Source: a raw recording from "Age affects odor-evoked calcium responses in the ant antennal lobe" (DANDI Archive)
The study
The authors image odour-evoked calcium signals in the antennal lobe of living clonal raider ants (Ooceraea biroi), comparing ants about two weeks old (nurse-like) with ants about two months old (forager-like). Ants received five general odorants, two alarm pheromones or paraffin oil solvent; odours were at 3% or 48%.

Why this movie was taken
It is one of many recordings in that collection, not chosen for what it shows. A 61-day-old worker receives 3% isopropanol, a general odorant, triggered from 2.4 to 7.4 s. GCaMP6s reports calcium in Orco-positive olfactory sensory axons in the glomeruli (two-photon). Right antennal lobe; up is lateral, right is anterior, though the picture may be rotated or mirrored. Top row: mean of 4 planes 25-70 µm deep; bottom: 4 planes 85-130 µm. Left: fluorescence; right: dF/F against the first 3 volumes (dark grey none, brighter a rise, black a fall). 40 volumes, 1.21 s apart, 0-47.18 s; 0.385 µm per pixel. Only 8 of 33 planes are used, so some glomeruli are missed. Planes are aligned in x and y only; depth motion and bleaching are uncorrected and can cause flicker, mottling or dimming.

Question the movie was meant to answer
Does calcium in the antennal lobe change when this older ant is given 3% isopropanol, and if so where and when?

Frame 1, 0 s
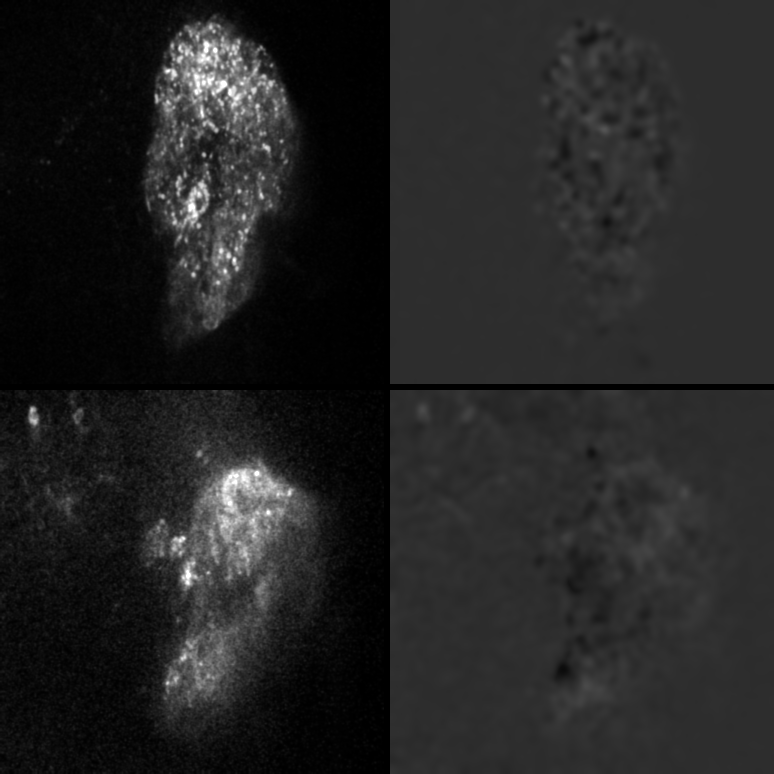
The antennal lobe is the ant's first olfactory relay, and here its input axons are at rest before the odour arrives. Sensory neurons in the antenna carry receptors built from a tuning subunit plus Orco. When an odorant opens these channels, spikes travel to the lobe, and calcium enters the axon terminals and triggers transmitter release. In insects generally, neurons sharing a receptor converge on one glomerulus, where they drive projection neurons to higher brain centres and local interneurons adjust the output. Raider ants have roughly 500 glomeruli, so an odour could engage only a few. GCaMP6s here reports the sensory input, not the projection neurons' output.

Resting fluorescence outlines the arbors: dense puncta, probably terminals and varicosities, fill the shallow lobe, with a ring-like glomerular outline toward its medial part. Deeper, axons form a broad lateral mass and a separate medial one, with small clusters along the posterior side. Brightness here reflects axon density and reporter level as much as calcium.

The dF/F map shows only fine mottling and a small dark spot at the deep medial edge, with no coherent glomerular rise. This volume belongs to its own baseline, so such differences probably reflect noise or slight movement. Isopropanol at 3% is due at 2.4 s; a real response should brighten whole glomeruli across successive volumes.

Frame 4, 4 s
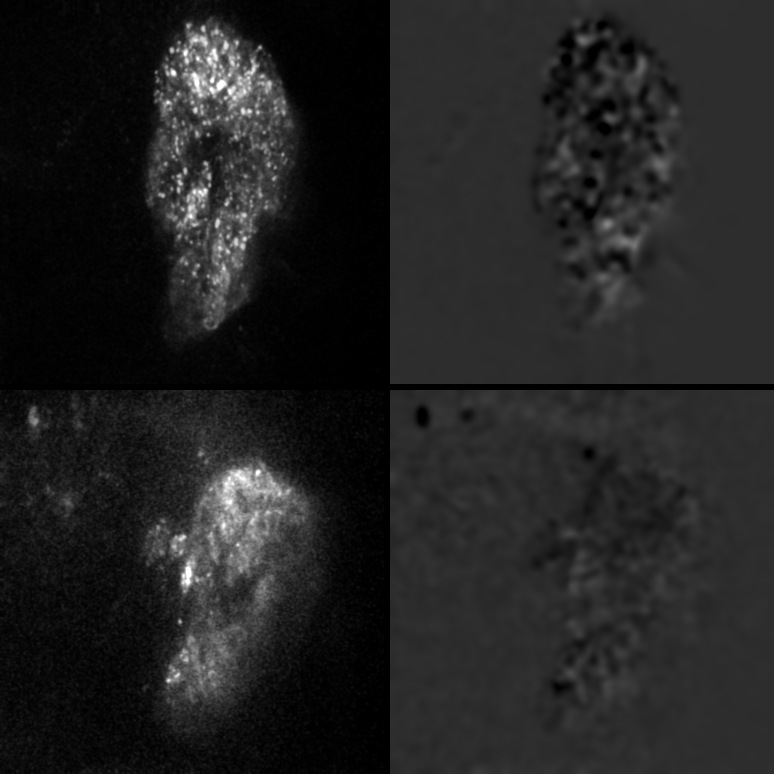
The sensory axons show no clear answer to isopropanol yet, although this volume begins about 1.2 s after the trigger. The shallow lobe now has paired rises and falls, strongest near its medial end, but much of this pattern was already there at 1.2 s, before any odour, and had largely gone at 2.4 s. The ring-like glomerular outline blurs in the same two volumes and sharpens between them, so the tissue is probably shifting in depth, perhaps with the ant's own movements or haemolymph pumping, and carrying different terminals into the imaged planes.

The medial-end brightening is somewhat stronger than before the odour, so a small calcium rise could be hidden within it. In the deep lobe, axons show only weak mottling. Odour must still reach the antenna and open Orco channels, and GCaMP6s itself takes hundreds of milliseconds to brighten, so a delayed response remains possible. A rise that persists in the same glomerulus would be more convincing.

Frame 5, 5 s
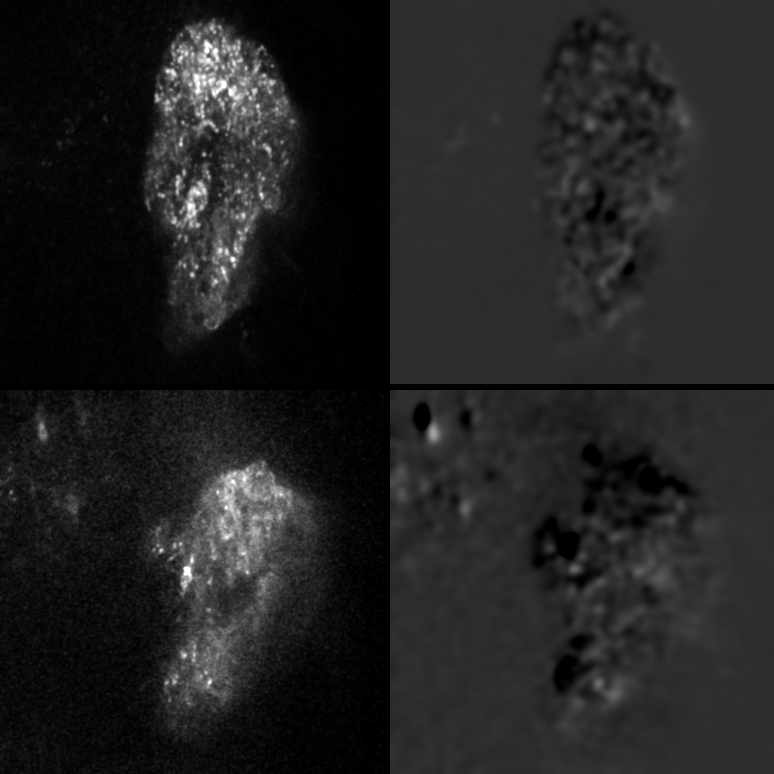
The sensory axons still give no convincing calcium response, about 2.4 s after the trigger. Instead, the deep lobe has probably moved. Signal falls sharply along its lateral edge, in the posterior clusters and beside the medial mass, where a smaller rise lies just anterior and medial to the fall. An isolated bright structure outside the lobe, lateral and posterior to it, shifts the same way and leaves a matching fall and rise. The posterior clusters also break into different puncta, as expected if other terminals have entered the planes.

In other insects, local interneurons can reduce calcium in sensory terminals, but inhibition would not displace structures. The faint rise in the anterior deep lobe is too diffuse to assign to a glomerulus.

In the shallow lobe, the medial brightening has mostly faded with the odour still on, which weakens the idea that it hid a calcium rise. The ant may be moving in reaction to the odour, but motion also preceded it.

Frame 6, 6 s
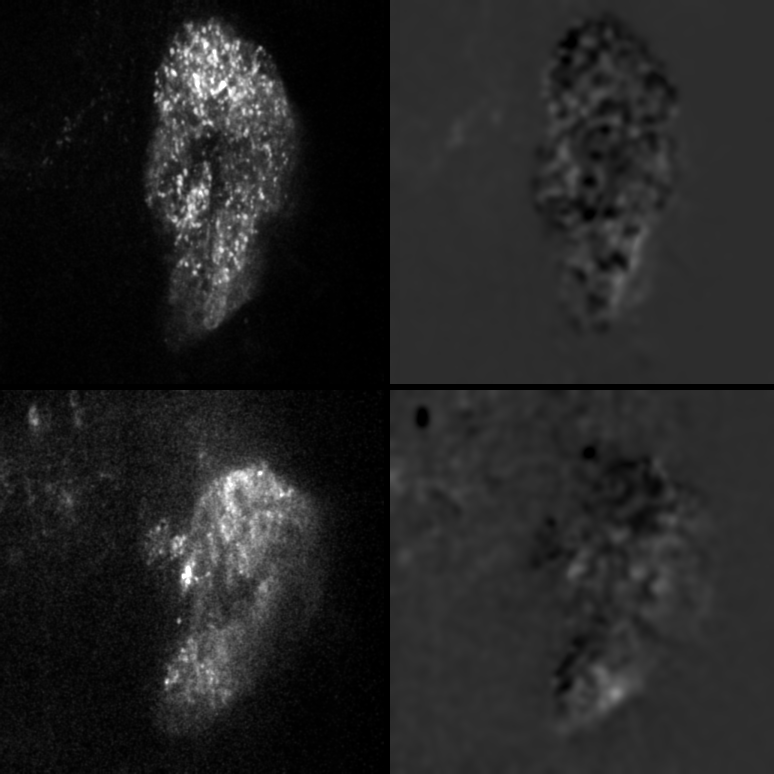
The deep lobe is moving back towards its resting position, and as it does, one patch of sensory axons emerges as the first candidate for a calcium rise, about 3.6 s after the trigger with odour still on. The posterior clusters have largely regained their puncta, and the structure outside the lobe has moved back, losing its bright partner. The falls along the lateral edge have weakened too, as expected of displaced tissue rather than inhibited terminals.

The rise on the anterior side of the medial mass has not faded with them; it is now brighter and more compact, and the weak anterior patches in the broad lateral mass also remain. Isopropanol may be activating receptor neurons that end there. But falls still flank the medial mass posteriorly, so residual displacement could also produce it.

In the shallow lobe, the ring-like outline has blurred again and a thin rise follows the anterior medial margin beside falls, more like a depth shift than a filled glomerulus.

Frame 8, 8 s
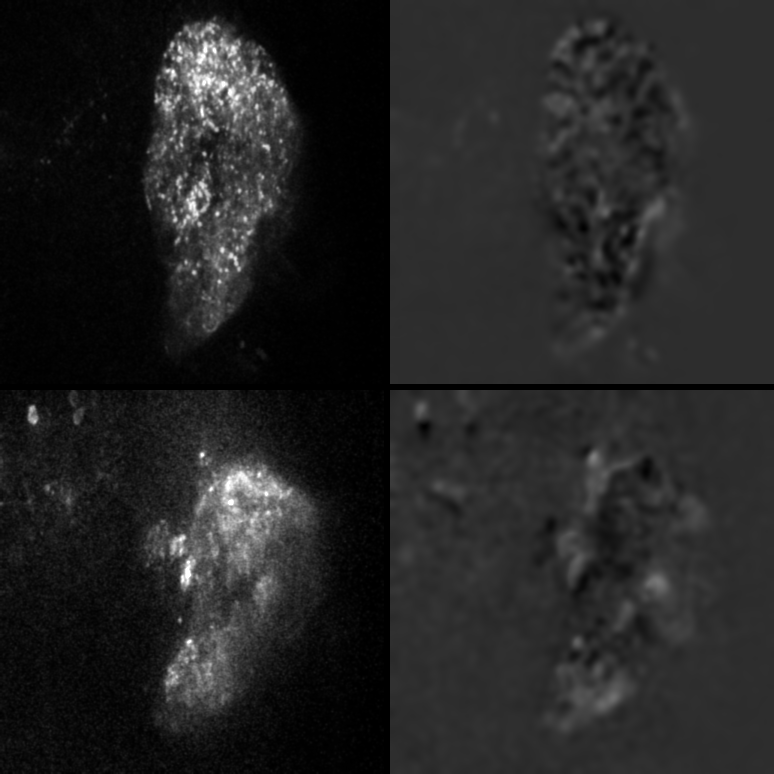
Receptor axons at one spot in the deep lobe now look the likeliest to be answering isopropanol, about 1 s after the odour ended. On the anterior side of the broad lateral mass, a faint patch from the previous note has become a compact, rounded rise, with a matching brighter spot in raw fluorescence. It grew from about 20% above baseline at 5-6 s to 36% at 7 s and 40% now, as expected if calcium accumulates in one glomerulus's terminals and GCaMP6s decays slowly. In another recording of this ant, 3-hexanone activates a glomerulus within about 2 µm of this place, so the spot probably lies on a real glomerulus.

The lobe is still moving. The structure outside it now pairs a rise laterally with a fall medially, and thin rises trace the deep lobe's posterolateral edge, suggesting a shift laterally. The anterior spot held its place through this change, which favours calcium, but displacement may still account for about half of its rise.

The medial-mass rise I proposed earlier has instead dimmed and spread, weakening it as a candidate. In the shallow lobe, the ring-like outline is sharp again, and rises mostly follow its margins. A small rounded rise of about 18% on the posterior side is new. A patch at about this place also brightened in this ant's other isopropanol recording, so it is a second, weaker candidate if it persists.

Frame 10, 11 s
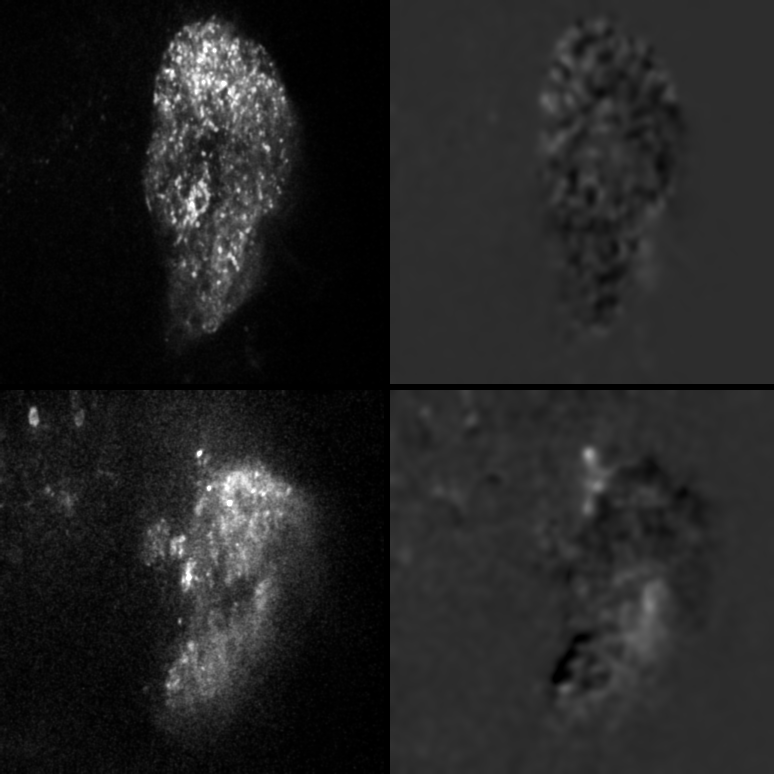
The deep axon patch I favoured at 8 s is now fading as a brief isopropanol response might, but tissue displacement overlaps it and keeps the case open. The compact anterior rise fell from 40% at 8 s to 23% about 2.3 s after the odour ended, and is at about 17% now. That fits calcium being cleared from terminals as GCaMP6s decays, but in this last volume a longer streak has appeared, overlapping the spot and extending medially toward the medial mass.

This second rise is probably displacement. Over the same volume, the rise along the medial edge of the medial mass vanished, a sharp fall opened along its posterior side, and puncta there lost definition in raw fluorescence, resembling the earlier shift at 5-6 s. A delayed response after odour offset is possible but would not explain these paired changes. The brightening beads at the posterolateral edge also probably reflect shifted or refocused terminals.

In the shallow lobe, the anterior-margin rises have faded. The small posterior patch has lost its rounded shape but stays about 11% above baseline. It could be slow decay or a boundary held slightly off its baseline position, so it remains a weak candidate.

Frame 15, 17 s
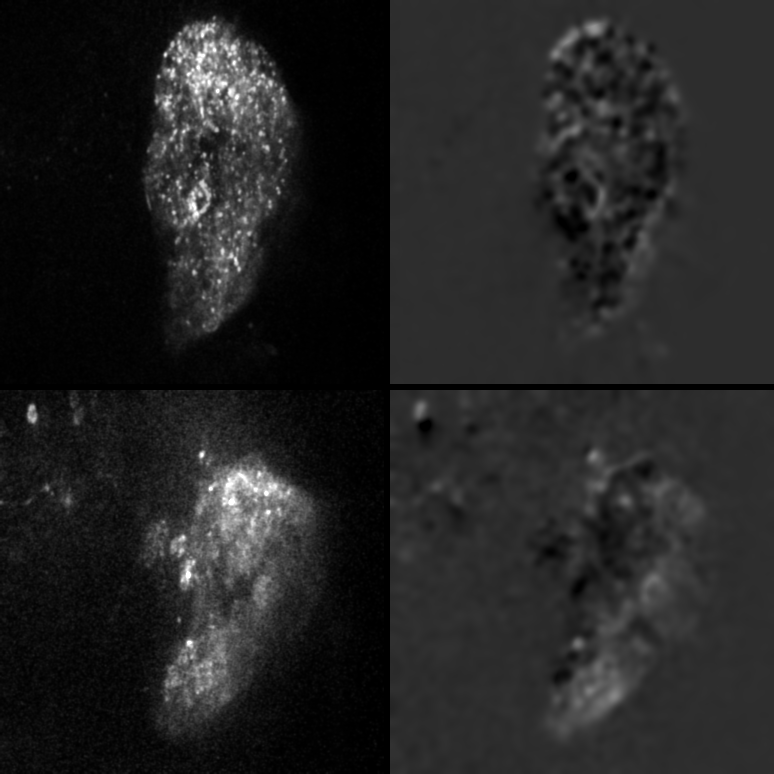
The deep sensory axons brighten most in this volume almost 10 s after the odour ended, but the lobe is probably still moving rather than giving a late response to isopropanol. The streak I noted at 11 s vanished within one volume. The medial mass then switched from a fall to a broad rise, lost it at 16 s and regained it more strongly now, about 40% above baseline, with sharper puncta in raw fluorescence. Calcium in one glomerulus's terminals should decay more smoothly.

The structure outside the lobe shows its lateral-rise, medial-fall pair again, weak at 16 s and strong now, while the posterior clusters darken. Different terminals have probably come into focus, although spontaneous activity cannot be excluded.

The spot I favoured at 8 s had fallen to about 7% by 12 s, then rose to about 30% at 13 s and again now, with near-baseline values at 15 s. Both returns came while the medial mass and the outside pair were also bright, so posture alone can probably lift this spot by up to three quarters of its 8 s height, and only part of that earlier rise need be calcium. In the shallow lobe, a thin rise along the ring-like outline, bordered by falls, also suggests a shift.

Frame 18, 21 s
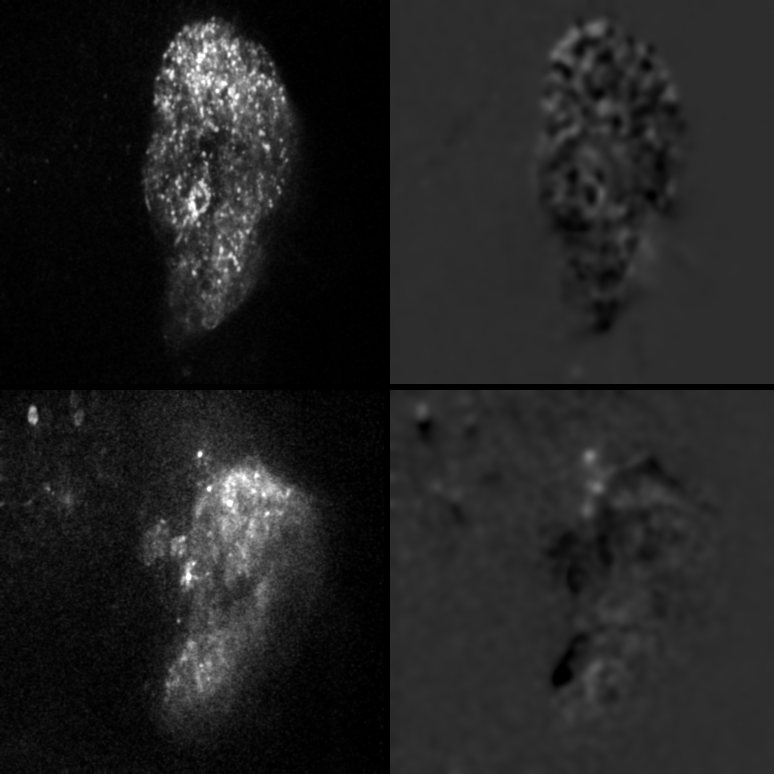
The broad brightening of the deep sensory axons subsides over this interval, and the way it does so supports tissue movement over a late isopropanol response. At 18 s the rise formed a band from the medial mass along the anterior side, probably spanning many glomeruli. As it faded over the next two volumes, a sharp fall that had opened along the medial mass's posterior edge remained. A bright punctum there has also disappeared from raw fluorescence, so terminals have probably shifted out of the imaged planes. The fading alone could fit calcium clearance and GCaMP6s decay, but the persistent fall could not.

The spot I favoured at 8 s shows no distinct rise now. Beads along the posterolateral edge stay bright, but the pair outside the lobe also persists, so the tissue may have settled slightly away from its baseline position. In the shallow lobe, axons still show mixed rises and falls, without a filled glomerulus.

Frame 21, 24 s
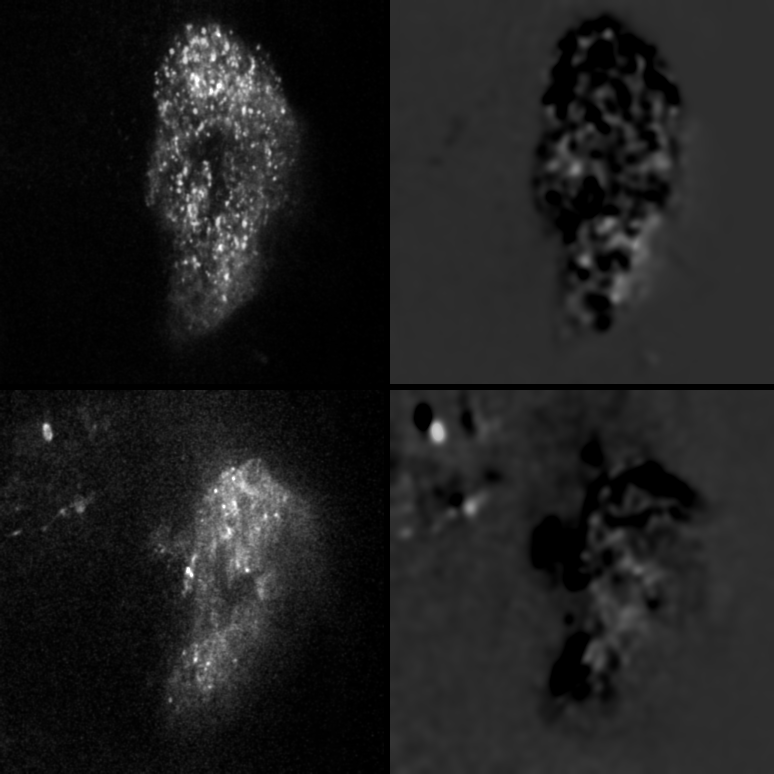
The whole antennal lobe moves abruptly at 24 s, almost 17 s after isopropanol ended, and different sensory axons now lie in the imaged planes. In the shallow lobe, the ring-like outline is replaced by scattered puncta and the dark central gap widens. In the deep lobe, most of the posterior clusters and the bright lateral margin disappear. The structure outside the lobe shifts about 5 µm anteriorly and 3.5 µm medially. A thin, beaded process, faintly visible before the jolt, shifts too and now stands out beside a second, fainter rounded profile that lies between the structure and the lobe. Falling calcium could dim terminals, but it could not rearrange this anatomy. The shallow lobe hardly moves sideways in this volume, so its change is mostly in depth; because the outside structure shifts relative to it, the tissue probably tilted or deformed. Muscle contraction, gut movement or haemolymph pumping could have done this, but nothing here shows which.

Just before this, the medial mass brightened broadly at 22 s and mostly faded within one volume, repeating the earlier unstable rises. The patchy rises now, between deep falls, probably reflect newly imaged axons, so they cannot be read as a late odour response.

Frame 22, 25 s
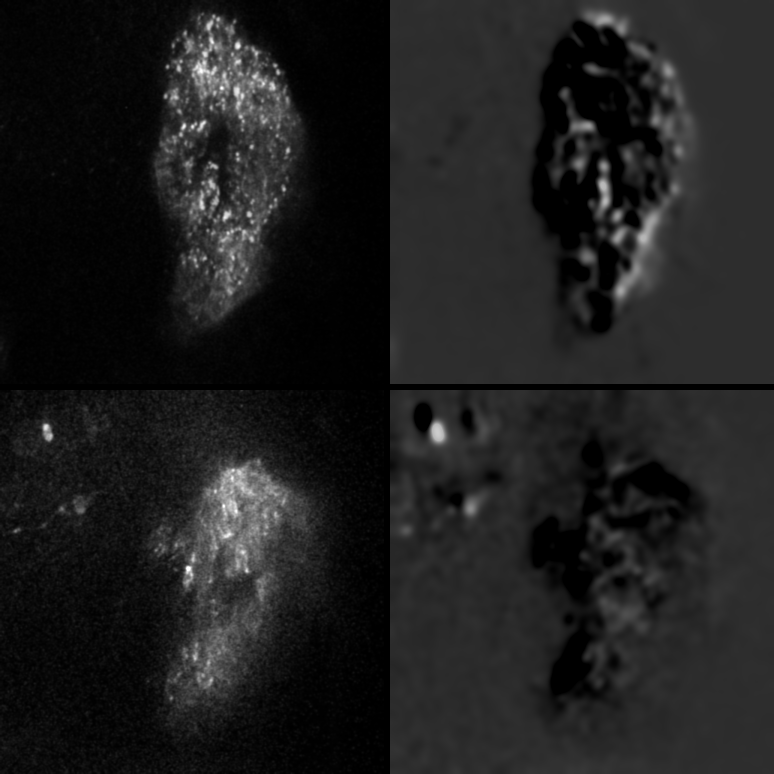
The antennal lobe has not sprung back from its jolt, and its shallow part is still moving or deforming about 18 s after isopropanol ended. The shallow axon field has shifted about 2.6 µm anteriorly and 1.4 µm laterally: signal falls along its posterior margin and rises along the anterior margin and lateral tip. The axon-poor central gap has narrowed to a slit, and the beaded rise beside it matches a row of puncta, so terminals have probably moved next to the gap rather than filled with calcium. A glomerular response should not trace the lobe's edges.

The deep lobe changes little. The structure outside it and the beaded process near the second profile hold their new positions, and the posterior clusters and lateral margin remain mostly dark, with only a small posterior group of puncta slightly clearer. Shallow and deep tissue therefore shift differently, which supports tilt or deformation, although imperfect alignment between planes could contribute. With different axons now compared against the old baseline, calcium changes here are unreadable.

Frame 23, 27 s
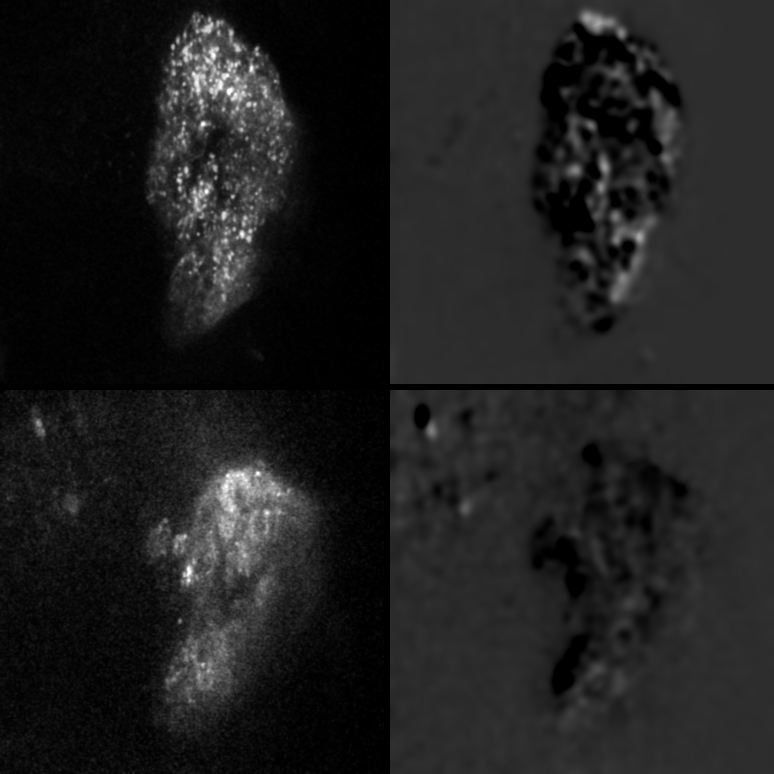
The antennal lobe is partly relaxing back towards its resting position, about 19 s after isopropanol ended, which fits a brain that was pulled and is now recoiling. In the shallow lobe, the axon field has slid back posteriorly, so the falls along its posterior margin break up and the anterior rim rises narrow. The slit-like central gap is less sharply defined, and the beaded rise beside it weakens.

The deep lobe now recovers as well: the posterior clusters and lateral margin regain fluorescence, the dark falls shrink, and the beaded process outside the lobe leaves the imaged planes. The bright structure lateral to it dims and moves posteriorly and slightly laterally. Terminals refilling with calcium could brighten the lobe, but would not carry away neighbouring structures.

Recovery is incomplete: rises still trace the shallow anteromedial edge and lateral tip, and falls remain along the posterior clusters and medial mass. No glomerulus fills coherently, so this gives no evidence for a late odour response.

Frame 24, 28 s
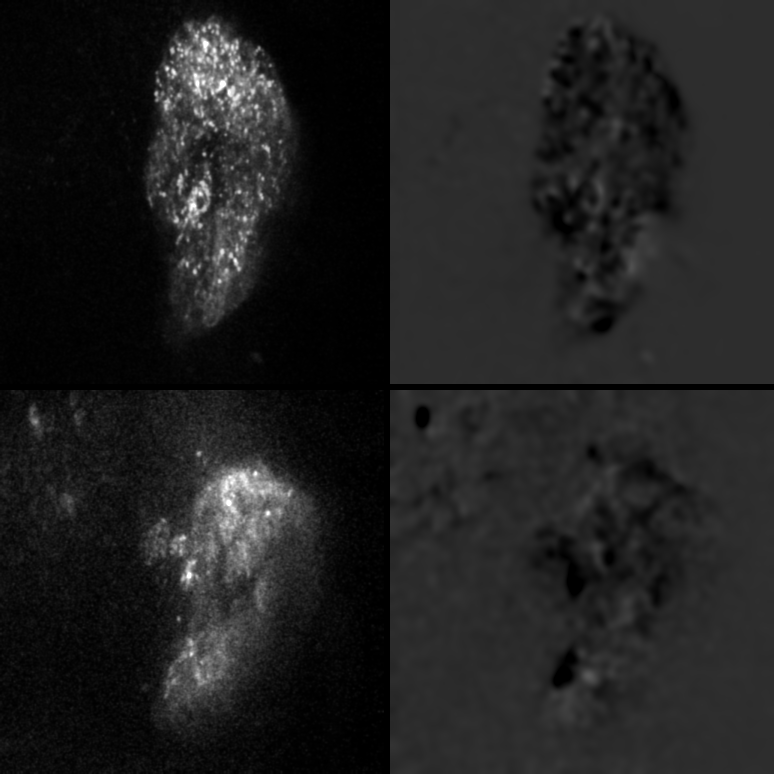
The antennal lobe has now recoiled most of the way to its resting position, about 21 s after isopropanol ended. In the shallow lobe, the ring-like glomerular outline is sharp again beside a wider central gap, and the strong rises along the anteromedial edge and lateral tip have nearly vanished together with the deep falls. Simultaneous loss of opposite changes, as the familiar anatomy returns, is what elastic recoil would produce; calcium clearing from terminals would remove only the rises. The jolt therefore probably left no gross lasting deformation in the shallow lobe.

The deep lobe follows: the posterior clusters are well defined, and the fall along the medial mass shrinks. Recovery is still incomplete, because that fall keeps a small rise beside it, and the shallow medial tip and margins remain below baseline. Slight residual displacement or bleaching could explain this. With axons near their baseline positions again, the map is more readable, and no glomerulus stands out as active.

